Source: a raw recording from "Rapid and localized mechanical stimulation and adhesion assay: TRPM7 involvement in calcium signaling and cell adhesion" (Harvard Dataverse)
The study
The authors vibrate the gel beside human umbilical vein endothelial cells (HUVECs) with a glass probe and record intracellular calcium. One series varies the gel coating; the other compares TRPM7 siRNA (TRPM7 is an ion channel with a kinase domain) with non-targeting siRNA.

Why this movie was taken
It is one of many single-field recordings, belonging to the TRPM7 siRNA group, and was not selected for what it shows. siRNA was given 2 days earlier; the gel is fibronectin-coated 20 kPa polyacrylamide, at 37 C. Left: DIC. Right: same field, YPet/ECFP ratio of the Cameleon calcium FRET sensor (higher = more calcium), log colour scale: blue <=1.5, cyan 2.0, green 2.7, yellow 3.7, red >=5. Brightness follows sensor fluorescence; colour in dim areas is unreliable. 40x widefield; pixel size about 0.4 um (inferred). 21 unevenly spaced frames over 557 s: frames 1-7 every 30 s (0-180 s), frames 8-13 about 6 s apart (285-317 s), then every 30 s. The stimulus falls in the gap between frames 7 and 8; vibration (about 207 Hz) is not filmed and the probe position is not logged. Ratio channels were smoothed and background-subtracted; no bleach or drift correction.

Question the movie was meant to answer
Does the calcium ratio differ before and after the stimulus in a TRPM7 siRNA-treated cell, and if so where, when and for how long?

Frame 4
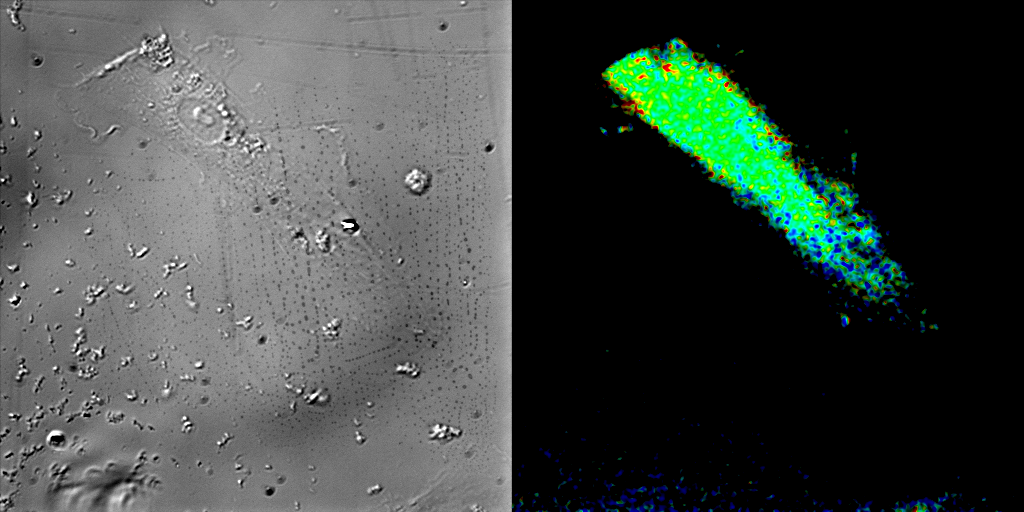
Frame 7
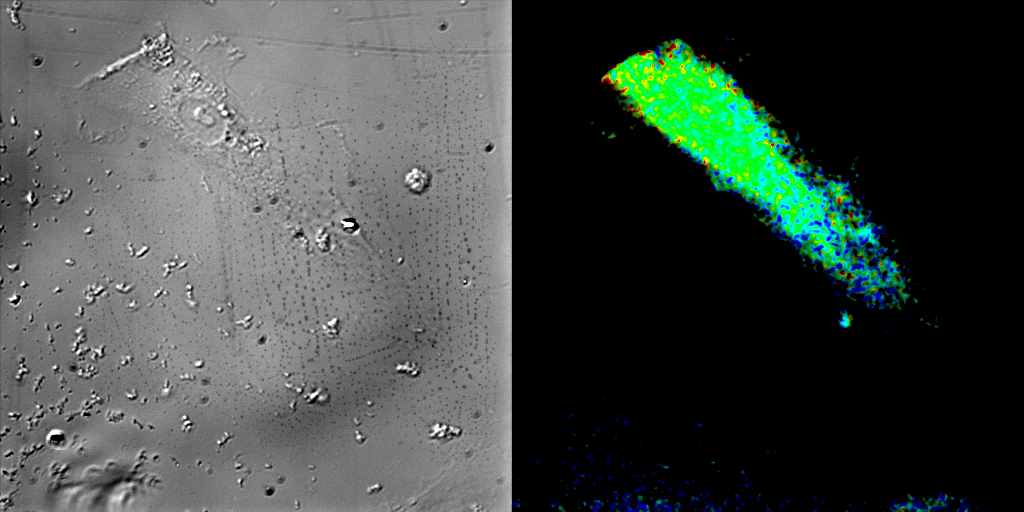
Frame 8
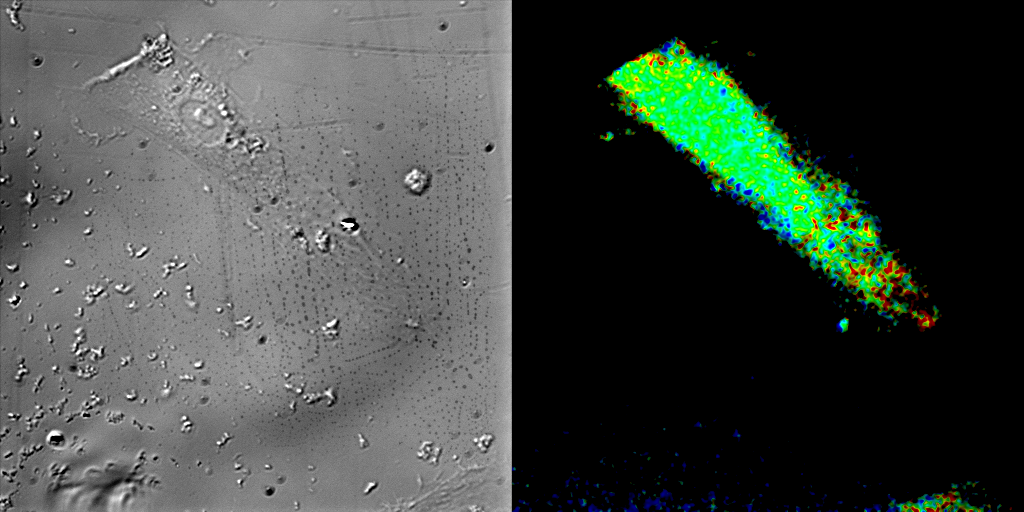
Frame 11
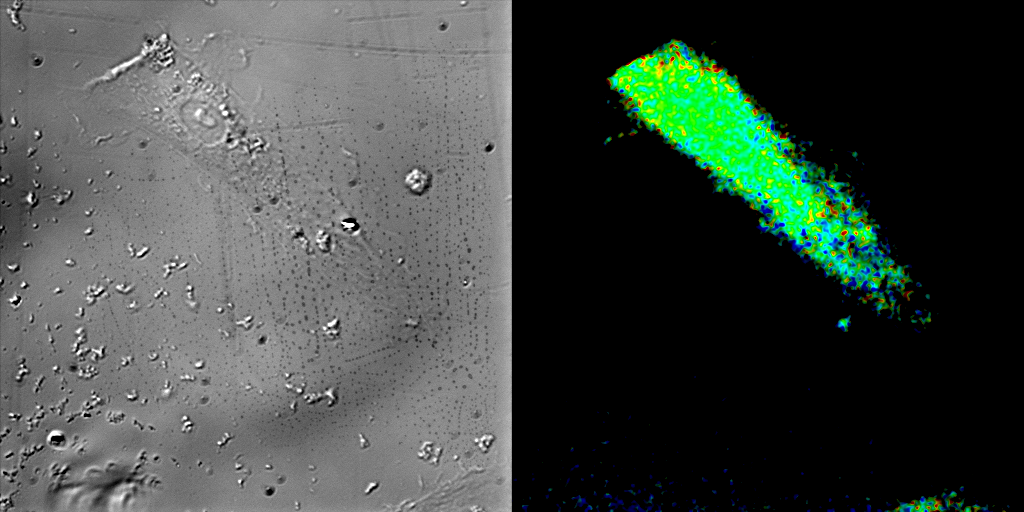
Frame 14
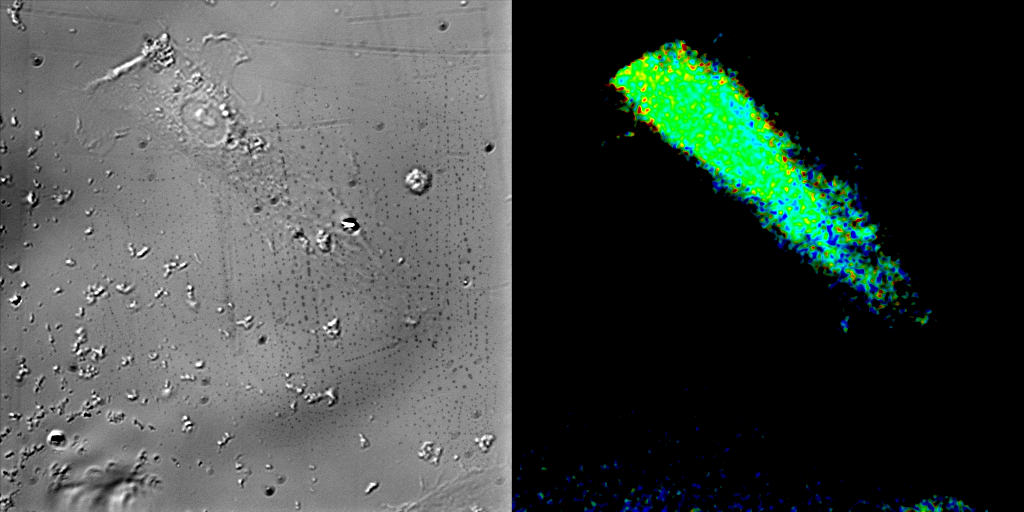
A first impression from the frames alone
Brief calcium rise confined to the tail after the stimulus, without recruiting the cell body. Seen: in the first frame after the gap (285 s by the log) the far tail has gone from about 2 to about 3.4 and the rise is graded toward the body, while the nuclear region stays near 2.5. The tail is close to baseline by about 310-317 s. Equally dim margins at the nuclear end do not rise, so low signal alone does not explain it. Established: force-gated entry in endothelial cells is often amplified by phospholipase C and ER release into a whole-cell rise. Inference: entry occurred in the tail but did not ignite regenerative release, because TRPM7 was reduced, because the stimulus was weak or distant, or because the thin tail couples poorly to stores. The 105 s gap could hide an earlier whole-cell phase that had already recovered in the body.

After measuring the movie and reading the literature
Calcium rise confined to one cell end
After the gel was vibrated, calcium in one blood-vessel cell rose for about 25 seconds at one end and faded toward the nucleus without a whole-cell response, a local pattern that the same laboratory had already described in untreated cells.

What cannot be tested comes first: the raw channels, the probe position, the moment of stimulation and the TRPM7 level of this cell are all missing. The finding is therefore a description of one event in one cell; its mechanism and cause are open.

This elongated endothelial cell answered the gel vibration at the end away from its nucleus. The tail ratio went from about 2.1 to 2.9 in the first frame after the gap, 3.0 six seconds later, and was near baseline by 317 s. By thirds, the tail rose 31-34 %, the middle 2.5-5 % and the nuclear end not at all. The tail stood 15-16 standard deviations above the other frames, whose own largest excursion was 3.0. 'Confined' needs softening: the middle third rose slightly but measurably (z up to 5.9).

Dim pixels do not explain it. At matched brightness, margins at the nuclear end held near 2.9 while the tail went from 2.2 to 3.3, and a uniform background error able to lift the tail would have driven those margins to about 5.3. Smoothing and colour clipping blur and compress the rise but would not place it in one end for four frames. The 105 s gap could hide an earlier phase, though the tail was still at its peak at 285-291 s. Opposite movement of YPet and ECFP remains unproven. An unweighted fixed mask shows incomplete recovery; it is biased by black pixels.

A second cell at the frame edge rose by the same frame, so the probe probably stood between the two; this is inference.

Elsewhere the pattern did not repeat cleanly in any of five movies. Two of two measurable non-targeting cells responded throughout; one began graded (far:near 0.53) and evened out in six seconds. Of three other TRPM7 siRNA movies, two were non-responders by the 10 % rule and one was graded, sustained and borderline.

The phenomenon is already in print. The source paper calls near-probe transients with weaker distant change typical. The 2011 paper from the same first author defines this 'local' class, finds it in 20 % of control HUVECs, and shows that emptying stores or blocking phospholipase C makes most responses local. This cell meets that definition, with far:near about -0.05 against a cut-off of 0.5.

Local entry without store amplification thus fits precedent but is untested here. TRPM7 loss as the cause is not supported: 1 clean local response in 4 TRPM7 movies, a 20 % control rate, and a one-blot knockdown reported as inhibition 'to 74%'. What is left is a group question, local versus global fraction by siRNA, which the deposited movies could answer.

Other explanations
Reasons it stayed local:
1. Ordinary cell-to-cell variation or weak stimulus coupling, unrelated to TRPM7 (about 0.6). For: 20 % of control HUVECs responded locally with a similar device. Against: that device was about 140 Hz with the tip inserted in the gel, so the rate may not transfer; 2 of 2 non-targeting cells here were global.
2. TRPM7 reduction (about 0.12). For: gadolinium shifts HUVECs to local responses; non-targeting cells 2 of 2 global. Against: among the three other TRPM7 movies two were non-responders and one was borderline (0.53 in its first frame), so none is a clean local response; unmatched distance; knockdown rests on one Western blot reported as inhibited 'to 74%'.
3. Thin tail with few stores, or dilution in a thick body under widefield (about 0.2). Not excluded.
Artefacts:
4. Background or low-signal error (about 0.03). Against: equally dim nuclear-end margins do not move; a uniform ECFP offset that lifts the tail would push them to about 5.3 (model). Unresolved: opposite movement of the channels. If brightness tracks YPet, YPet rose 33 % and ECFP fell 3-9 %; if it is the channel sum, ECFP was flat to +6 %.
5. Focus or movement (about 0.03): should scale both channels alike; nuclear-end ratio unchanged.
Smoothing, hue coding and clipping compress or blur the rise but cannot create it in frames 8-11 at one end only. The 105 s excerpting gap could hide an earlier phase.

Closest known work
Nearest: PMC3203865 (opened; Nishitani's 2011 paper). HUVECs on gels with the same kind of sensor; defines local responses ('little or no response at the distal part of the cell body'), 20 % of controls against 80 % global; Gd3+, thapsigargin, U73122 and ML-7 made most responses local. Same phenomenon and proposed mechanism. Differs: about 140 Hz, tip 13 um away and inserted, no TRPM7 siRNA. Left as new: only the untested local-versus-global fraction under TRPM7 siRNA.
PMC4422584 (opened; source): same cells, probe and sensor; calls distance-graded local transients typical. No spatial analysis by siRNA group.
PMC4337650 (opened, passages): TRPM7 siRNA cut laser-tweezer-induced calcium oscillations in human mesenchymal stem cells, 1 of 21 against 9 of 20. Different cell and stimulus.
PMC6692577 (opened, passages): endothelial TRPV4 entry is local unless amplified at IP3 receptors.
PMC6685976 (abstract only): Piezo1-dependent local flickers.

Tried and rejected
Background offset (rejected by matched margins and model). Lower-left haze as ratio control (dropped: near the lower colour limit). Locating the probe from DIC change (inconclusive: debris moved over much of the field) or a single-source fit (finds only the tail maximum). Separate channels from hue and brightness (ambiguous). One-flank localisation (not supported). Fixed-mask recovery (biased by black pixels). ATP signalling to the second cell (one search; both cells rose by the same first frame, so order cannot be told). My first reading of D1-C12 as a repeat was withdrawn: by thirds it is a non-responder.

